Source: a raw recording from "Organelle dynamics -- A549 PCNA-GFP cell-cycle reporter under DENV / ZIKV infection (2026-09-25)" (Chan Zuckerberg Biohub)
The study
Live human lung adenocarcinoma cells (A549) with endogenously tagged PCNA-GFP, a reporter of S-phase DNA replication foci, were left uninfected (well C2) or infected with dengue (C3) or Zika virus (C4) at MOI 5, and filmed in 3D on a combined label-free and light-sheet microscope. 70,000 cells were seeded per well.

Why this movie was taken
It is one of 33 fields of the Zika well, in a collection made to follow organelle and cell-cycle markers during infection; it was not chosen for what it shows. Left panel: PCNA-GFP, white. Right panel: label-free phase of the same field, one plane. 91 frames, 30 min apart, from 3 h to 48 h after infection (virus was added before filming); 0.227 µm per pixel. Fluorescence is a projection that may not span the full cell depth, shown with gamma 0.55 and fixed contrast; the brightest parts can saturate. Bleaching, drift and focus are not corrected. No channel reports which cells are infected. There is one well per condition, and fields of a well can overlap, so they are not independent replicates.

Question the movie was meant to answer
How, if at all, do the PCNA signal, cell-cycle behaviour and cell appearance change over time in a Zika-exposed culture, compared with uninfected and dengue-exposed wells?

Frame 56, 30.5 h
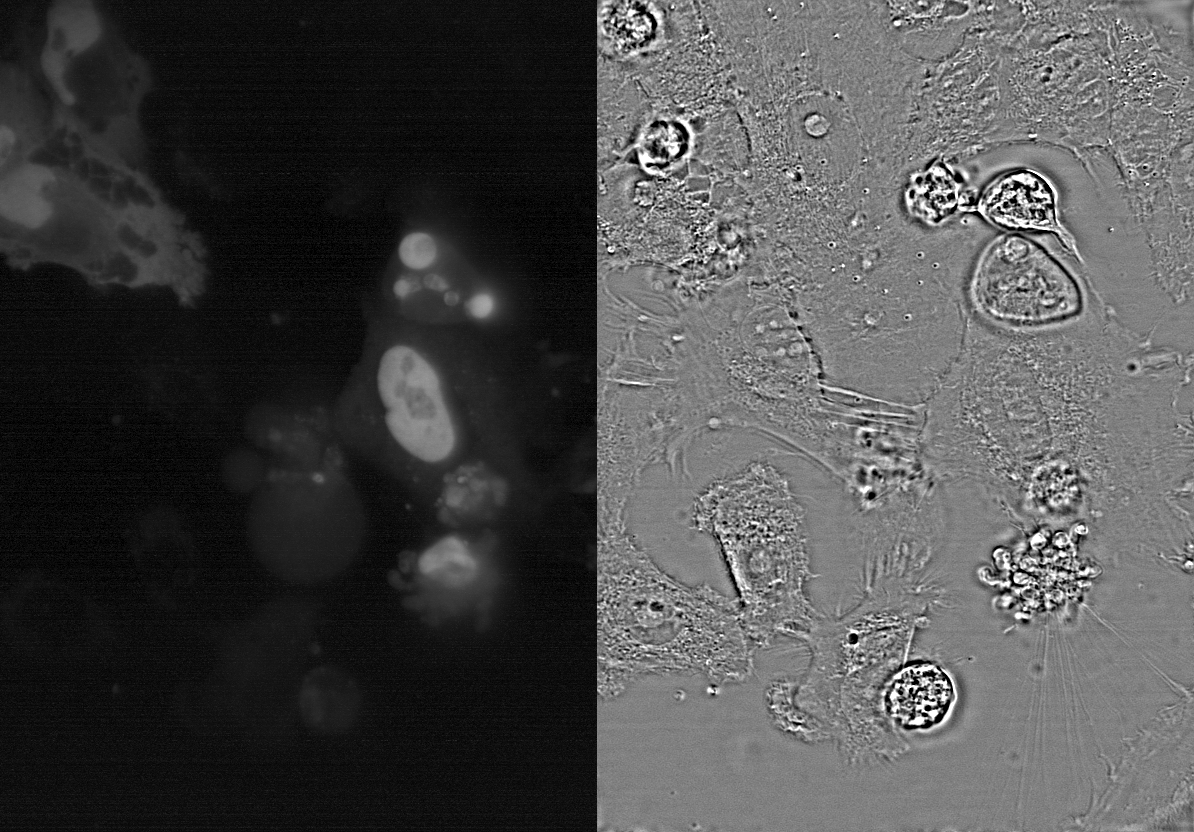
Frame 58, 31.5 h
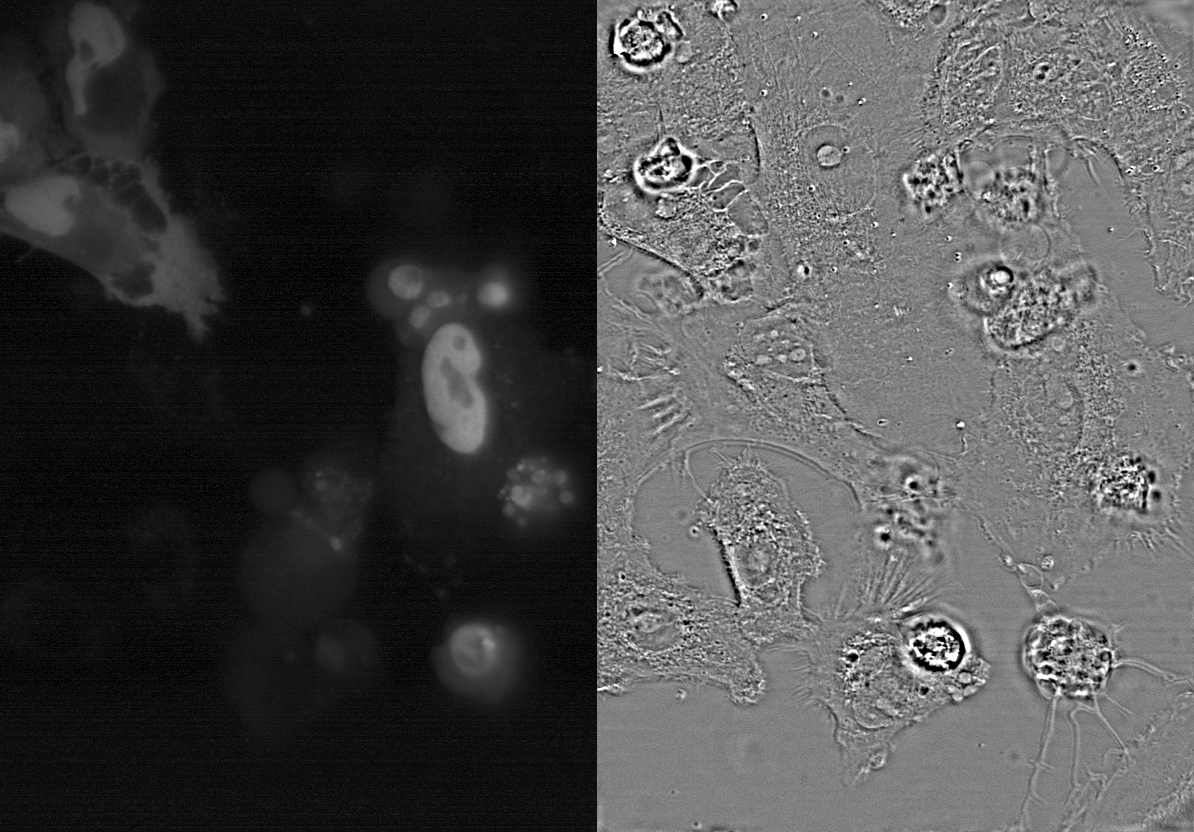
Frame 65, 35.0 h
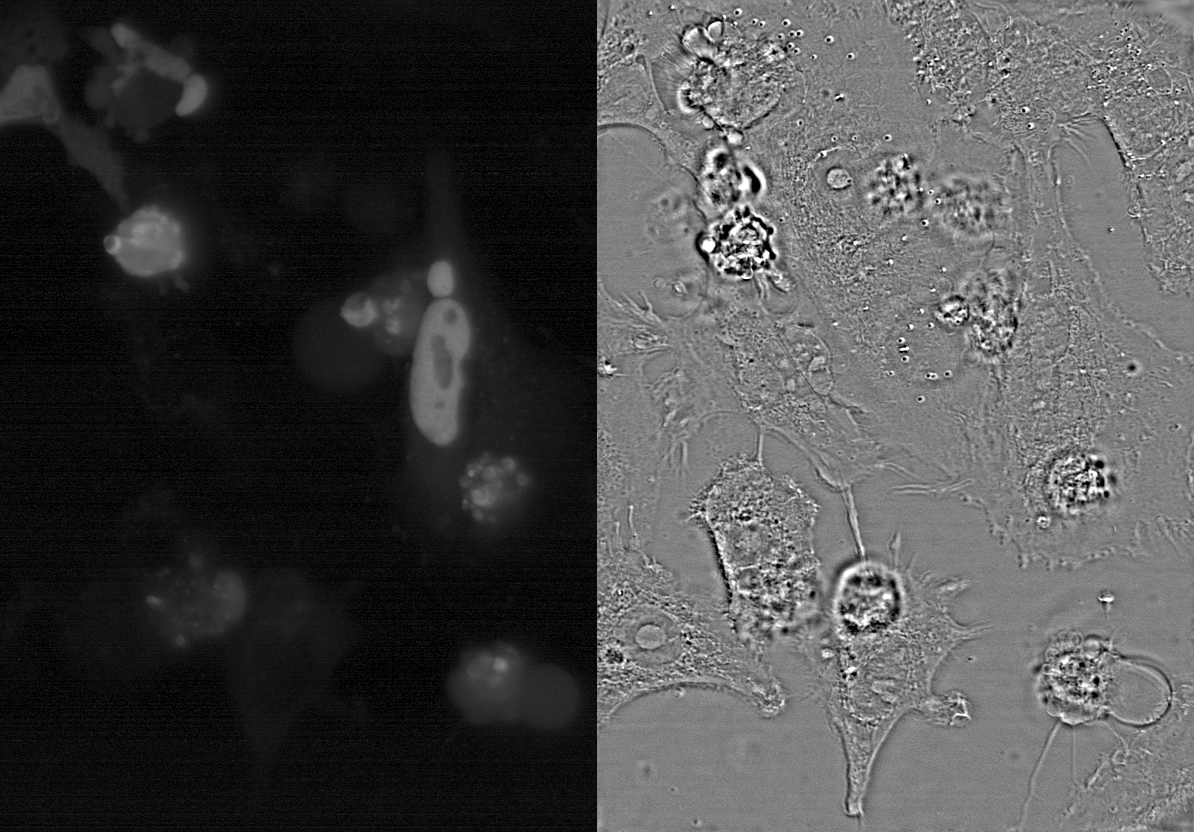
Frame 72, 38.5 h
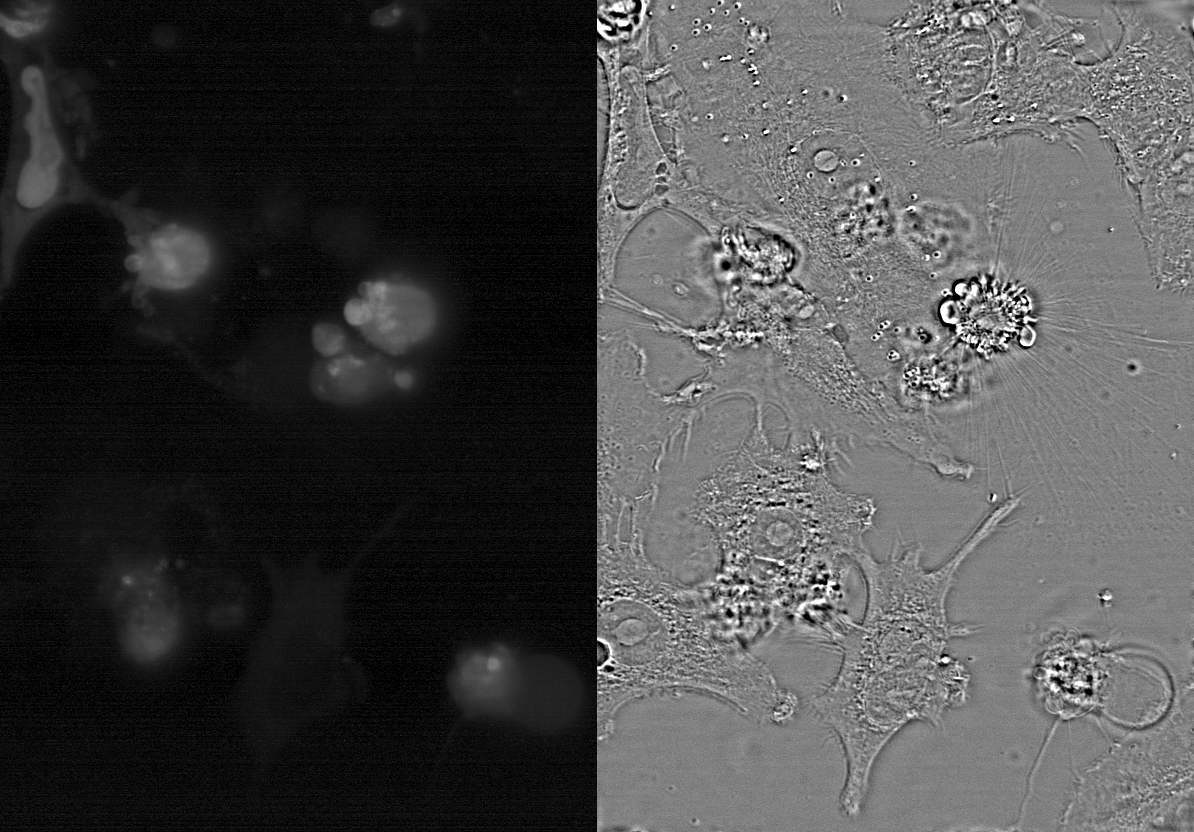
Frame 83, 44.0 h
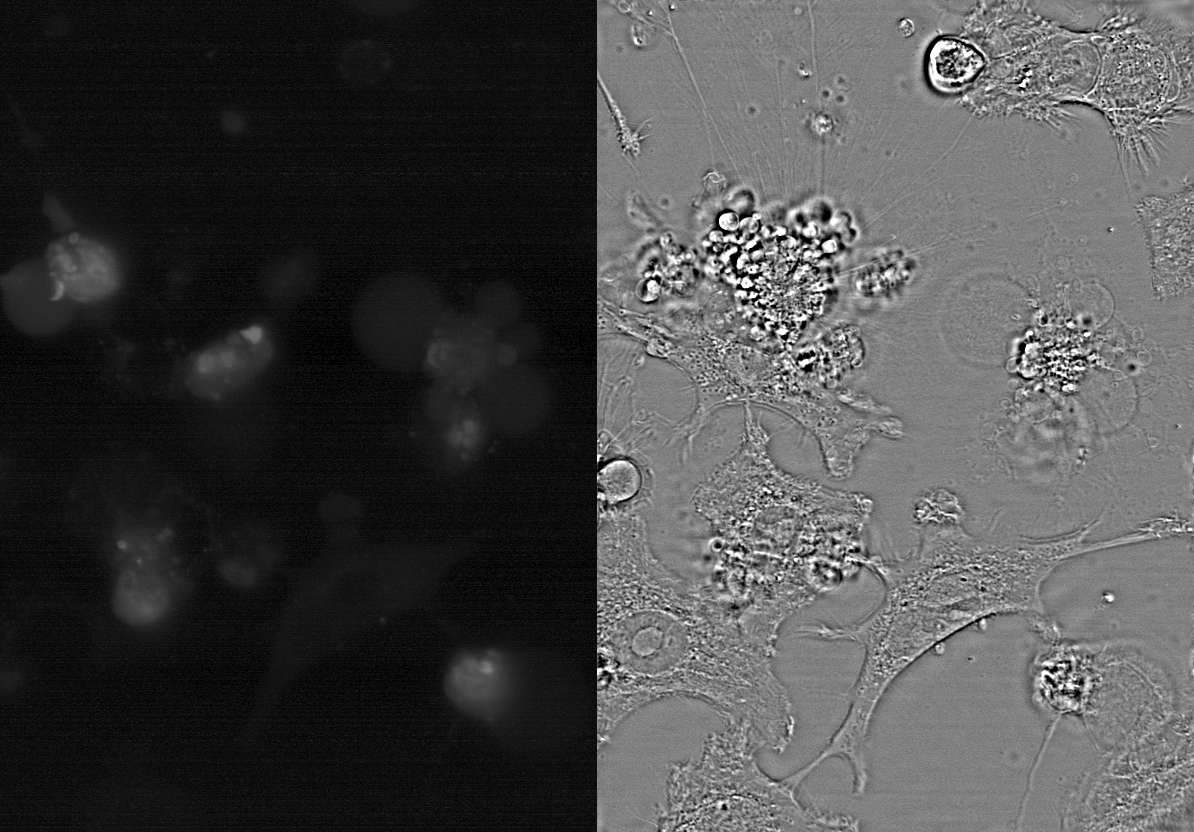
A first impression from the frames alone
The nucleus squeezes out a lobe, the lobe vanishes, and PCNA floods the cytoplasm an hour before the cell collapses. Seen: small buds appear at one nuclear pole at about 34.5 h and become a narrow-necked lobe by 35-36 h. At 37.5 h the lobe is gone, the nucleus is dimmer and the cytoplasm brighter, yet the main nucleus stays bounded with clear nucleolar gaps. The cell is a blebbed ball at 38.5 h. Known: thin nuclear herniations are prone to envelope rupture, and soluble nuclear proteins then leak. Inference: the lobe burst while the rest of the envelope, or a neck seal, kept part of the PCNA pool. The unusual feature is that compartment loss precedes visible cortical contraction, whereas in the upper-left cell and the lower-right daughter contraction came while the nucleus was still bounded. Mechanical rupture may therefore be a separate route into death here; early caspase cleavage of lamins or pores is the main alternative.

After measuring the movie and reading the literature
One nuclear hernia empties before a cell dies
In one cell of a Zika-exposed culture, part of the nucleus bulged out and filled with a nuclear protein for about two and a half hours, then the bulge vanished as the protein spread through the still-flat cell, which collapsed about an hour later.

This is one cell and one event. It cannot be tied to Zika: no channel says the cell was infected, and uninfected fields were sampled too coarsely to test absence. Rupture itself was not imaged.

PCNA is mostly nuclear in interphase, so its spread through a flat, non-dividing cell reports loss of the nuclear barrier. At 34.5 h a bud appears at one pole of the nucleus, facing a long process. Over 2.5 h its PCNA rises from 73 to 375 while the body's falls from 1214 to 905, the sum staying within about 5%. That argues for filling from the nucleus and against an engulfed fragment of the dead neighbour alongside. The sums depend on an unspecified projection, and body signal had already been falling before the lobe formed.

Between 37.0 and 37.5 h the lobe disappears. The body loses about a third of its signal, cytoplasm rises 1.7-2.9 fold, and the nuclear-to-cytoplasmic ratio falls from 6.9 to 2.5 and holds for 30 min. Only 26-44% of the lost signal is recovered in the measured cytoplasm. Edges are in place at 37.5 and 38.0 h; at 38.5 h the cell is a blebbed ball.

Of seven other deaths measured, two in this field and five in three other infected fields, none shows a sudden leak. Five are flat, two drift down over 2-3 h, and one of those lacks its last frame before collapse. Several more deaths were not measured. A tailed nucleus nearby lost its end bulb without an obvious flood, so lobes can retract harmlessly. Hence lobe retraction plus leaky pores remains the main rival to rupture.

I favour a ruptured nuclear hernia, about 70%. Whether it helped kill the cell or showed that death had begun is untested; I lean to the second. A review describes nuclear bubbles that rupture and discharge proteins as an early apoptotic event (PMC8508646), and abstracts describe a caspase-independent form involving Bax/Bak. Bleb-then-rupture is documented outside death, and its survival cost varies with cell type.

The record has no paper and does not mention this. None of ten searches returned a flavivirus report of it. What is new is small: a measured live example of a known kind. A rupture marker and a caspase sensor filmed every 2-3 min in 3D, with caspase and Bax/Bak blocked and uninfected controls scored alike, would settle the order.

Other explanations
1. Lobe drained back and nuclear pores became leaky (caspases or viral protease), about 17%. For: a neighbouring nucleus lost the bulb at its tail between frames 44 and 46 with no cytoplasmic flood seen, so lobes here can retract; a small cytoplasmic rise precedes lobe loss; Zika and dengue NS2B3 alter nucleoporins (abstract). Against: body and lobe lose signal in the same interval, then a plateau. Half-hour frames cannot exclude it.
2. Lobe left the projected depth, about 5%. For: only 26-44% of the loss is recovered. Against: cytoplasm rises 1.7-2.9 fold.
3. Bleaching, focus or exposure, about 2%. For: body signal declined before the lobe. Against: one compartment rises as another falls and background is flat.
4. Engulfed fragment of the dead neighbour, about 4%. For: a fragment touches this pole. Against: lobe gain matches body loss.
5. Mitotic entry, about 2%. Against: the nucleus stays bounded, then the cell blebs and fragments.

Not exclusive: the leak may occur in every death but too briefly to catch. Seven other deaths were measured. Six have data up to the last flat frame: 17.4 to 16.4, 11.1 to 11.9, 3.9 to 3.9, 7.7 to 7.8, 8.1 to 8.1, and one that falls 16.7 to 9.3 over 2 h. The seventh falls 13.3 to 8.2 over 3 h and its last frame before collapse was not measured. Those two drifts go against a clean contrast. Other deaths, including two upper-left cells with bright cytoplasm for hours beforehand, were not measured.

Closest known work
Nearest opened: PMC8508646 (review). It says an early event of apoptosis in mouse fibroblasts is lamin-depleted nuclear bubbles that hold nuclear proteins, rupture and discharge into the cytosol. Same sequence; differs in cell type and virus exposure. Left as new: one live example, with measured filling and timing, in a Zika-exposed A549 culture.
PMC13761373 (opened): nuclear blebs usually form first and are repeated rupture sites; the passages read do not link this to death.
PMC7529418 (opened; review): protrusions often precede rupture; death very rare in lamin-null fibroblasts, but one third of lamin-B1-null neurons died. No infection.
PMC7354628 (abstract in a check, passages): Zika and dengue protease alter nucleoporins in Huh-7; no live leak or bleb in what I read.
PMC7381349 (opened): Zika effects on PML bodies, mitochondria and lipid droplets; no nuclear hernia in what I read.
Abstracts only: PMC7184752 and PMC7501853, early caspase-independent nuclear leakiness or rupture involving Bax/Bak; PMC11883270, DNA density in blebs about half that of the body; PMC10754076, perinuclear flavivirus compartments.
None of 10 searches returned a flavivirus paper reporting a nuclear hernia that ruptures before collapse.

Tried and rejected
Automatic lobe/body splitting failed at frames 70-71, where there is no lobe; those values from a check are not used, and a registered frame-69 mask replaces them. Its threshold falls as the body dims, which may enlarge the lobe and neck slightly. Strict PCNA conservation is not claimed. The nucleolus/nucleoplasm ratio showed no clear change at the leak (0.44, 0.38, 0.40). Bright cytoplasm alone is not a sign of imminent death: upper-left cells carry it for hours, as do uninfected cells.

PROJECTION: the archive's projection type and depth are not given. If it is a maximum projection, summed intensities are not protein amounts and the body-to-lobe match is only indicative. Limited depth could explain missing signal or a tilted lobe, but not easily a rise across the cytoplasm. Phase is one plane, so slight contraction elsewhere could be missed.

